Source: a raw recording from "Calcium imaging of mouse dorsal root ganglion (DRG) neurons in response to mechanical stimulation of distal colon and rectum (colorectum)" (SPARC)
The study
The authors record dorsal root ganglion (DRG) neurons ex vivo, with the ganglia still connected to the colorectum, and apply distension, mucosal shear and then chemical stimuli (acidic hypertonic solution, inflammatory soup) to map which neurons respond and in which ganglia.

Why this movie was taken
It is one of many recordings made to survey thoracolumbar and lumbosacral ganglia. It shows the L6 DRG of mouse 20200110 (male, 14.8 weeks, saline group) during a mucosal shear trial (fluid flow along the colorectal lining). VGLUT2 neurons express GCaMP6f (brighter when calcium rises); widefield. Only a small share of a ganglion's neurons serve the colon. Top: fluorescence as deposited, reduced in size. Bottom: same field, aligned, each spot's rise over baseline relative to its surroundings (black none, white 4%), lightly smoothed; it hides field-wide changes, and focus shifts, movement or debris can light it up. Rings or crescents there during tissue shifts are probably dust. 175 frames, one in 12 of 2100, over about 35 s (timing taken from this mouse's other recordings); brief events can be missed. Stimulus onset and scale are not recorded. The recording was not chosen for its content and may be uneventful.

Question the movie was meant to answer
Do any neurons in this ganglion change their calcium signal during the mucosal shear trial, and if so which, when and where?

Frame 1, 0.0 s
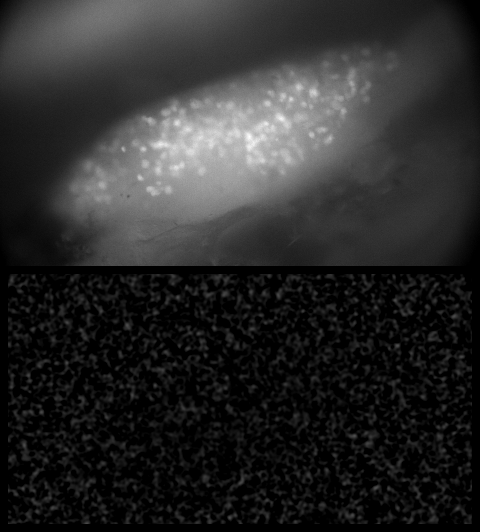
The L6 dorsal root ganglion houses the cell bodies of sensory neurons, each of which sends one axon branch to the periphery and another to the spinal cord. Its colorectal afferents are known to travel mainly in the pelvic nerve, mixed among a majority of neurons serving other targets such as skin, muscle and bladder. Fluid shear along the lining may deform endings in or near the mucosa and open mechanically gated channels, directly or through signals from epithelial cells. Spikes would then reach the ganglion and invade the soma, where voltage-gated channels admit calcium and GCaMP6f brightens. GCaMP6f rises within tens to hundreds of milliseconds and decays more slowly, so the trial asks which few somata fire.

At present the ganglion looks quiet. Well over a hundred VGLUT2 somata are visible at rest, crowded through its middle and one flank, while the soma-poor strip along the other flank probably holds axon bundles or deeper, out-of-focus cells. Their unequal brightness reflects indicator level, resting calcium and depth, so a bright soma is not necessarily an active one. The change map holds only fine, faint speckle that ignores the ganglion's outline, which is noise, with no soma standing above baseline.

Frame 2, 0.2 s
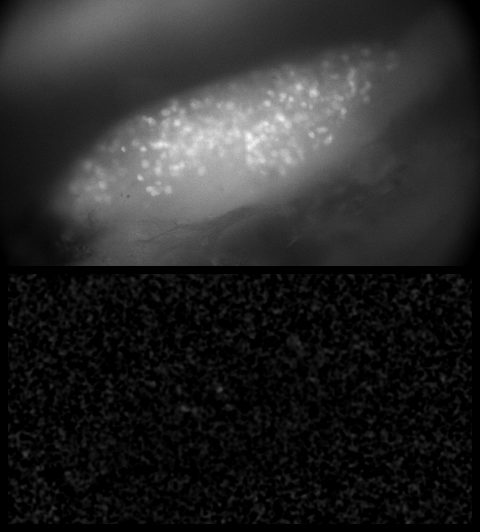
The ganglion is still essentially at rest, with no soma showing a convincing calcium rise. Two or three faint spots now stand slightly above the speckle in the change map. Two lie in the crowded middle of the ganglion and a more diffuse one lies toward its upper margin. Even a few spikes can admit enough calcium to lift GCaMP6f slightly within 0.2 s, so placement alone would not rule out weak firing.

The two mid-ganglion spots are probably not neurons, however. They fall on the rims of ring-shaped marks that light up at the same sites in this mouse's distension recording whenever the tissue moves, which is how dust fixed on the optics behaves. The spots barely exceed the flicker and are narrower than the in-focus somata around them. A real transient should persist or grow over the next few frames, because GCaMP6f decays over several tenths of a second or longer. Nothing ties these spots to shear.

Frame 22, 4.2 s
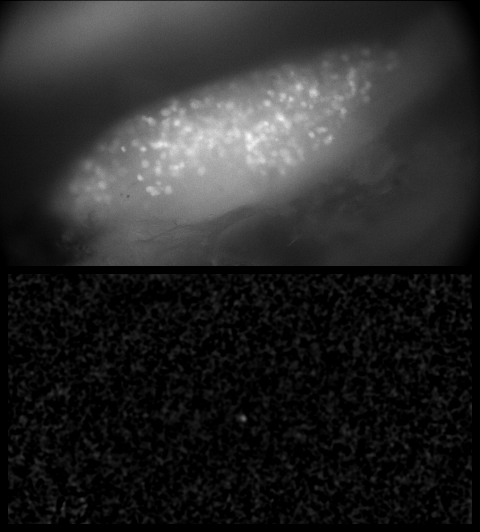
One neuron may now be starting to fire. A single compact spot stands clearly above the speckle at 4.2 s, in the middle of the ganglion, beside a dense cluster of bright somata near the soma-poor flank. It starts to rise at about 3.8 s and reaches roughly 2.4% by 4.2 s, a speed that suits spikes invading a soma and opening voltage-gated calcium channels. Its isolation favours one cell's calcium over a general shift, which should light the edges of many bright somata, and it does not coincide with any of the fixed dust rings.

Two things count against it. The spot is only a little over half the width of a typical in-focus soma and lies just beside the cluster, where no distinct cell body is resolved. The ganglion also makes its first small movements from 3.8 s, and faint streaks appear over the dark debris off its lower end, so the rise coincides with a mechanical disturbance.

The earlier mid-ganglion spots fade without growing, as dust marks would. The other somata stay quiet, and a link to shear remains unproven.

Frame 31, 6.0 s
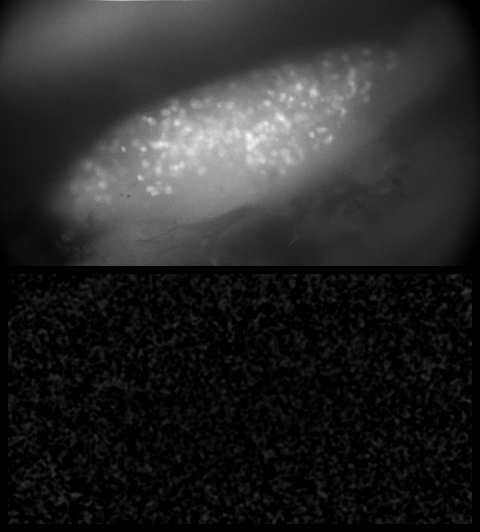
The candidate's rise was brief, and the ganglion is quiet again. The mid-ganglion spot was still above the speckle at 4.4 s, though dimmer, and had sunk into it by 4.8 s. A rise over about 0.4 s and a fall within about half a second is what GCaMP6f could give after one or a few spikes, as voltage-gated channels close and the cell buffers and pumps calcium out. Sustained firing should have kept it bright.

A simple slide does not explain it, because the tissue sits in much the same position at 4.0 and 4.6 s, yet the spot is rising at one time and nearly gone at the other. Between 5.2 and 5.8 s, streaks appear beyond the ganglion's upper end and over the debris at its lower end, from shifting tissue or drifting material, and the spot does not light again. A small local focus change or a passing particle still cannot be excluded, the more so as it is narrower than most somata.

By 6.0 s no soma stands out. The transient comes just as the tissue first moves. In this mouse's distension recording, movement also starts near 3.6 s and then recurs in four bouts, as stepped pressure would produce, so movement may mark stimulus delivery here too. A response to flow onset, spontaneous firing and an artefact all remain possible.

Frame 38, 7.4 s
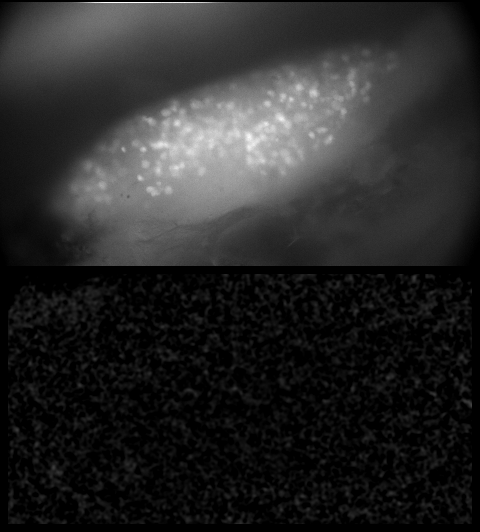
A neuron at the ganglion's tapered lower end may be weakly active, though the tissue has also begun to move more. A compact spot appears there at 6.2 s, strengthens slightly by 6.4 s and is lost by 6.8 s. A broader, fainter patch returns at the same margin at 7.0 to 7.4 s. The site overlaps a blurred, rounded cell body lying deeper than the sharp somata nearby. One or a few spikes there could give this time course, and blur would spread the signal. A small slide of the edge fits the brightening less well but cannot be excluded at this strength.

The preparation is certainly shifting. From about 6 s the ganglion jitters from sample to sample several times more than in the first 3 s, and by 7.4 s a faint haze has formed over the out-of-focus tissue outside it. Flow tugging on the attached colon could do this, though the stimulus itself is not recorded. The mid-ganglion candidate stays silent.

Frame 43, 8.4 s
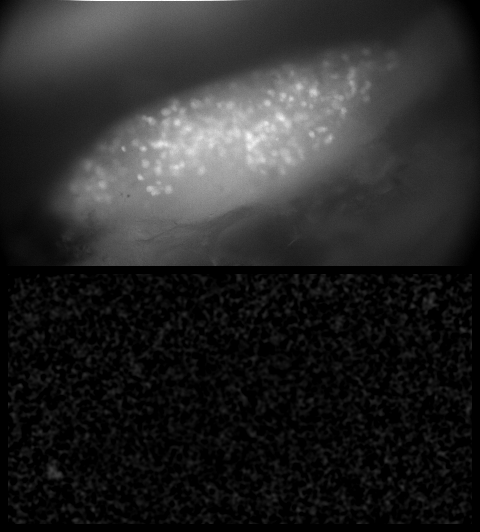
The tapered lower end of the ganglion now holds a small, sustained rise, most likely in a deep, out-of-focus neuron. The weak patch of 7.4 s tightens by 7.6 s, is clearest at about 7.8 to 8.0 s, and stays in place to 8.4 s, slightly broader and less even. Holding for about 0.8 s would suit repeated spikes topping up somatic calcium faster than the cell clears it.

The haze outside the ganglion weakens, returns at 8.0 s and is nearly gone by 8.4 s while the patch persists. The patch is wider than an in-focus soma, irregular, and peaks near 2.4%. Its place and breadth roughly match the blurred cell body at this margin, and an added rounded glow describes it better than an edge sliding or coming into focus. The tissue is still jittering, however, so a contribution from movement is likely and the signal remains weak evidence.

No other soma responds, and the mid-ganglion candidate stays silent.

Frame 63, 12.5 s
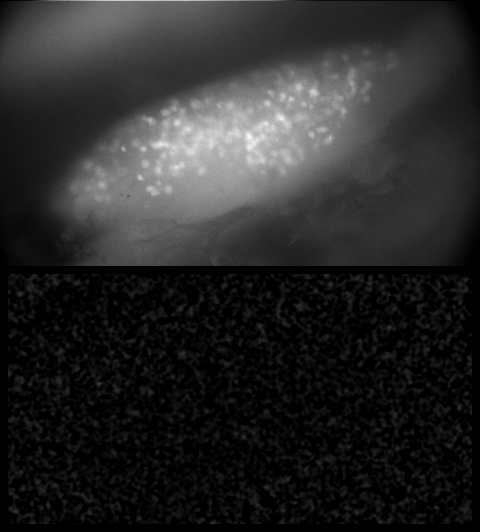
The probable neuron at the tapered end quietens. Its patch is fainter and more diffuse by 9.1 s and lost by 9.9 s, as somatic calcium would fall when firing stops. The weak, ragged smear at 10.5 s lies farther out, over the debris, so it is probably moving material rather than the same cell relighting.

In the soma-poor strip, a tiny fleck appears by about 10.1 s, is clearest at 11.1 s and is still faintly visible at 11.9 s. It does not lie where the 4.2 s spot was but some two to three soma widths away, so it gives no evidence that the earlier candidate has fired again. The fleck stays near 1 to 1.5% for about 2 s, which would need continued low-rate firing, but it is only about half a soma wide and no cell body is resolved there. A speck on or over the tissue is at least as likely. By 12.5 s it is hard to tell from the speckle.

No other soma responds, and nothing suggests recruitment of several colonic afferents by shear.

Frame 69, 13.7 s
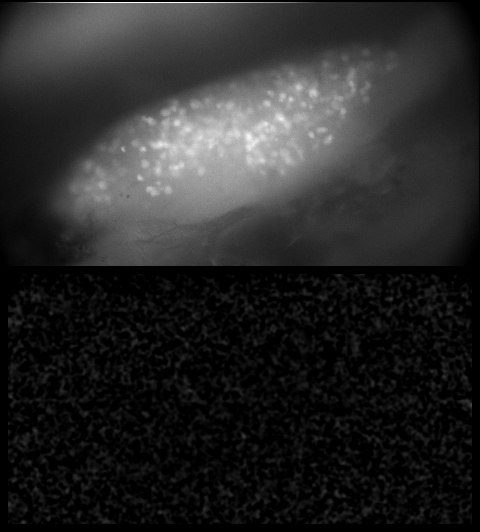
The ganglion stays quiet from 12.5 to 13.7 s, with no soma-sized calcium rise. The tapered lower end, where a deep neuron probably glowed earlier, is back to speckle apart from a faint trace at 12.9 s. The tiny fleck in the soma-poor strip is still just detectable at 12.9 to 13.7 s, holding its place at well under 1%. Steady persistence at one tiny site argues against random flicker, but it is too small and too constant to read as a soma firing in bouts, and it is not the place of the 4.2 s transient.

That earlier candidate shows nothing here, which argues against sustained firing in it, because repeated spikes should keep somatic calcium, and so GCaMP6f, raised across neighbouring samples.

The tissue is still jittering, so if this movement comes from the flow, the L6 neurons in focus are barely engaged by it. Single spikes may fall below detection.

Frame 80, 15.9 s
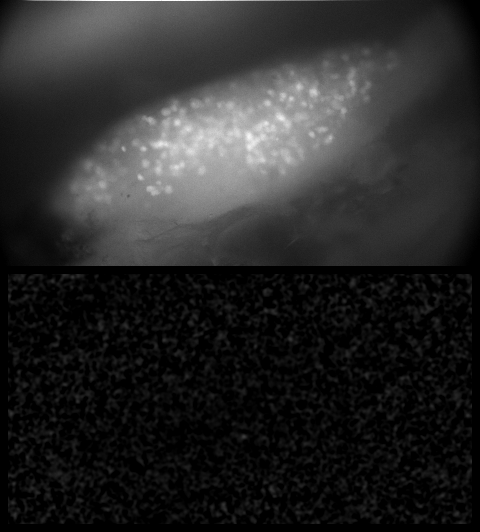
The L6 ganglion stays essentially at rest, with no soma-sized rise. The tiny fleck in the soma-poor strip strengthens slightly around 14.1 to 14.7 s and is still traceable to 15.9 s. It has now held one place for about 6 s, so it is not random noise. Continued low-rate firing in a small cell could keep calcium slightly raised, but the fleck is about half the width of a typical soma, and a fixed speck uncovered by the moving tissue would look as steady. It lies well away from the site of the 4.2 s transient, which remains silent.

At the tapered lower end, a faint smear at 14.1 s sits where the probable deep neuron glowed earlier and is gone by 14.5 s, too weak to count as renewed firing. A fleck at 15.1 s lies over the nearby debris and is probably moving material. No other soma joins in, so nothing yet shows shear recruiting a group of L6 afferents.

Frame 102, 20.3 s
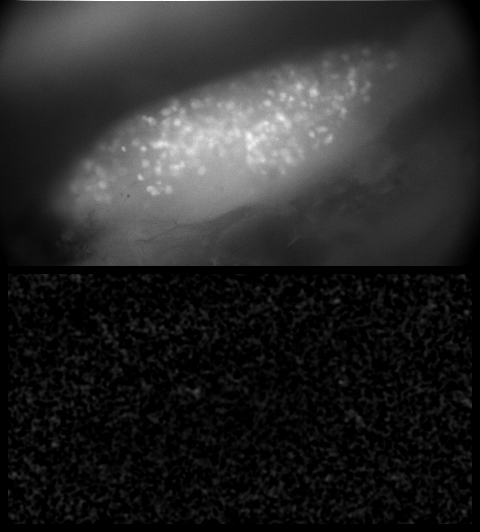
No L6 neuron shows a clear calcium response from 15.9 to 20.3 s. A small, uneven smear among the densely packed somata is just visible at 19.5 s, clearer at 19.9 s and slightly more compact at 20.3 s. Low-rate firing in one cell could raise somatic calcium this little, but dust is the better explanation. The smear is drawn out sideways along the rim of one of the fixed ring marks, and a second arc lies over the neighbouring ring. In this mouse's distension recording the same marks brighten along the same rims when the tissue is pushed in one direction. The ganglion is at its most displaced here, between about 16 and 20 s, which is when such marks should show.

The fleck in the soma-poor strip fades, and the site of the 4.2 s transient stays silent. A faint patch at the tapered lower end at 17.3 s, over the probable deep neuron, is gone by 18.1 s and is too weak to interpret. Nothing indicates that shear is recruiting a group of afferents.

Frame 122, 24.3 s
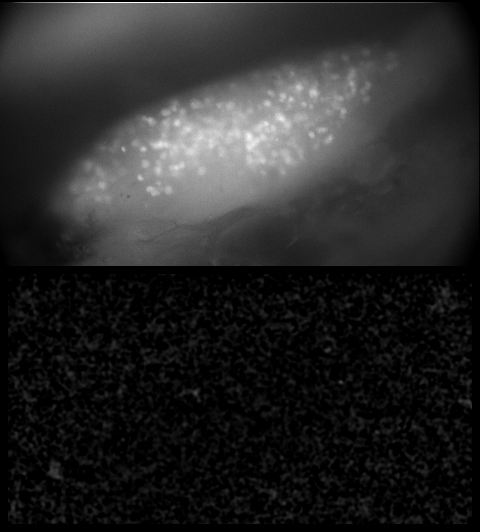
The ganglion shows no clear evoked response from 20.3 to 24.3 s, and the persistent marks are mostly not neuronal. The smear in the crowded middle stays throughout, is strongest near 23.1 s and keeps its outline along the rim of a fixed ring mark, so it is dust offset by displaced tissue rather than a cell firing tonically. The faint spot that strengthens toward the upper end from about 23.3 s also falls within one of these marks. A tiny fleck at the edge of the soma-rich region, toward the upper end, lasts throughout too. It is off the rings, but it is less than half a soma wide and sits on the edge of a bright soma, where a steady small offset would look the same.

The tissue is still displaced and jittering, and from 22.9 s a diffuse haze builds beyond the upper end, where no somata are visible. By 24.3 s the tapered lower end lights again as a broad patch over the blurred cell body that brightened near 8 s. Its return to the same place makes a deep neuron there more credible. Nothing shows shear recruiting a group of afferents.

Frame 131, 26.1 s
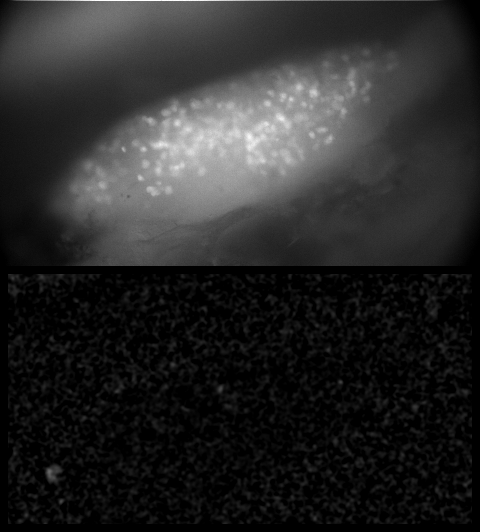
A deep neuron at the tapered lower end is probably starting to fire more strongly. Its patch is almost lost at 24.9 s, returns weakly by 25.1 to 25.5 s, and then brightens quickly into an uneven crescent by 26.1 s, already above its level near 8 s. It lies over the same blurred cell body, and the neighbouring somata at this end stay flat, so calcium building in one cell fits better than a sliding edge.

The two spots in the crowded middle are not a pair of co-active neurons. Both are clearest at 25.5 to 25.7 s, in a row with a fainter arc, and both fall on the rims of fixed ring marks that light together in this mouse's distension recording when the tissue is displaced. Dust revealed by a shared shift explains why they brighten almost together; haze returning beyond the upper end at 25.7 s fits this. By 26.1 s the first is lost and the second has dimmed.

The tiny fleck toward the upper end persists without growing. No broader recruitment by shear is evident.

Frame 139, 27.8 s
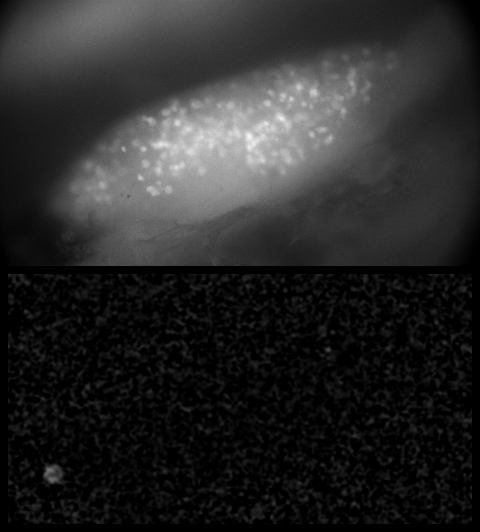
The neuron at the tapered lower end now gives the strongest change of the recording so far. Its patch climbs to a peak at about 26.8 to 27.6 s, near 5% at its centre, and forms a rounded, uneven disc or ring over the blurred cell body there. A rise over about a second suits a train of spikes admitting calcium faster than the soma clears it. Its breadth suits an out-of-focus cell, and GCaMP6f confined to the cytoplasm may add to the hollow look, though noise could too.

Tissue movement explains it poorly. The sample-to-sample jitter stops after about 26.2 s, when the dust marks in the ganglion's middle also go dark, yet this patch keeps brightening. When the tissue steps back at 27.8 s, it does not jump. An added rounded glow fits it far better than a slide or a refocus. The same spot also brightens with each bout of movement in this mouse's distension recording, which suits a colorectal neuron, but it means coupling to movement cannot be fully excluded.

The tiny spot among somata toward the upper end, clearest at 27.0 to 27.2 s, sits within a fixed ring mark and is probably dust. One responding cell is not recruitment of a group.

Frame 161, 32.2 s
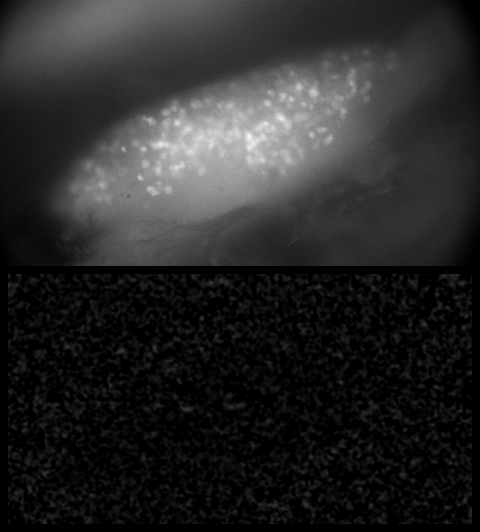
The neuron at the tapered lower end recovers from 27.8 to 32.2 s, and no other cell is recruited. Its signal falls smoothly to about half by 30 s, breaks up into a fading crescent by 30.0 to 30.8 s and is gone from the map after about 31.4 s. A fall with a half-time near 2.5 s is slower than GCaMP6f should show after one or a few spikes, so firing probably tapered off while the cell cleared its calcium. The tissue is nearly still during most of this time, and a brief jolt at 30.8 s does not relight the patch, so settling tissue is a poor explanation for the gradual decline.

The tiny spot toward the upper end holds its place to about 29.4 s and is lost by 30.8 s, but it lies within a fixed ring mark. The faint arcs in the crowded middle keep their places throughout and trace the lower rims of two other such marks. They are dust, not somata filling with calcium.

If the end of jitter at 26.2 s and the step back at 27.8 s mark the end of flow, this decay is the cell recovering after the stimulus. That timing is inferred, not recorded.

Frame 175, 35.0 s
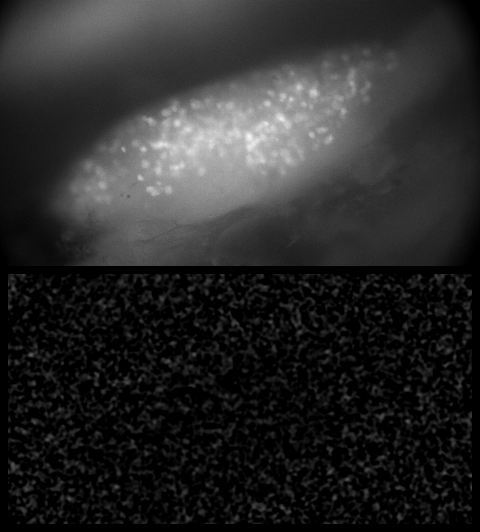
The L6 ganglion ends the recording near rest. The neuron at the tapered lower end stays dark, so it has recovered. Among the somata toward the upper end, a faint patch appears at 33.6 s, tightens by 34.0 s and holds its place at 34.6 s, but it lies within the same fixed ring mark as before and is probably dust. The tiny fleck at the edge of the soma-rich region brightens at 32.6 s and fades over the next second. It is too small to read as a whole soma firing. The mid-ganglion arcs stay fixed to about 34.6 s on the rims of other dust marks. At 35.0 s the speckle strengthens everywhere, inside and outside the ganglion, so it is noise that could mask any small remaining signal.

Over the whole trial, one neuron probably responded: the blurred cell at the tapered end, weakly near 8 s and clearly from about 25.7 to 31 s. The brief 4.2 s rise is a second, weaker candidate. No group of neurons is recruited, although in an earlier survey about half of the L6 colorectal afferents detected responded to shear (PMC6513768). An unrecorded onset, single spikes and out-of-focus cells leave a weaker shear response possible.

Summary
The L6 dorsal root ganglion houses sensory neurons that relay signals from the colorectum and other targets to the spinal cord. Mucosal flow should deform afferent endings. Resulting spikes would invade the soma, open calcium channels and brighten GCaMP6f. Here well over a hundred VGLUT2 somata are visible, but nearly all stay near baseline for all 35 s.

The strongest change is probably neuronal. At the tapered lower end, a patch overlapping a blurred cell body brightens weakly at 6.2 to 9.5 s and strongly from about 25.7 s. It peaks near 5% at 26.8 to 27.6 s, then fades smoothly to baseline by about 31.4 s with a half-time near 2.5 s. An added rounded glow fits it better than a slide or refocus, and neighbouring somata do not change.

A smaller spot rises by about 2.4% mid-ganglion at 3.8 to 4.2 s and is gone by 4.8 s, as one or a few spikes could produce, but it is narrower than most somata. The mid-ganglion smear and pair (19.5 to 25.9 s), the later arcs and the upper-end spots lie on ring marks that recur in this mouse's distension recording, so they are dust. Tiny flecks elsewhere are too small to be whole somata.

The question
The movie answers this partly. One neuron, at the tapered end, probably changes its calcium signal, weakly near 8 s and clearly from 25.7 to 31 s (see 26.1 and 27.8 s). The mid-ganglion spot at 4.2 s is a weaker candidate. No group of neurons responds together.

Stimulus onset is not recorded, but the tissue offers an indirect clock. The ganglion moves from 3.8 s, jitters strongly from about 6 to 26.2 s and steps back at 27.8 s. The distension recording shows four bouts of movement, as pressure steps would give, and another animal's shear recording shows one displacement from about 5.4 to 27.5 s. Flow therefore probably ran from about 4 or 5 s to about 27 s. On that reading the 4.2 s rise falls near onset, while the tapered-end neuron peaks near the end of flow and recovers afterwards. A strong, widespread response among in-focus cells is unlikely, but single spikes, events between samples, other deep cells or a field-wide change could have been missed.

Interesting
1. The tapered-end neuron also brightens during all four bouts of the distension trial. Some L6 afferents, called muscular-mucosal, respond to both distension and shear (PMC6513768), so this could be one. Confidence is moderate that it is a neuron and low for the class, because the tissue moves in both trials. Refocusing on that cell, full-rate traces, timed flow and lidocaine on the nerve would test it.

2. The 4.2 s rise coincides with the first tissue movement. It could be a brief onset response, spontaneous firing or a passing particle. Confidence is low, because it is small and single. Repeated flow onsets with a calcium-insensitive reference would separate these.

3. Tissue movement may report stimulus delivery, with flow tugging on the attached nerves. Colonic contraction is a less likely source if nifedipine was in the bath, as in an earlier version of this preparation (PMC6513768). I am confident of the movement but not of its source. Logging pump timing, colon motion and ganglion position together would settle it.

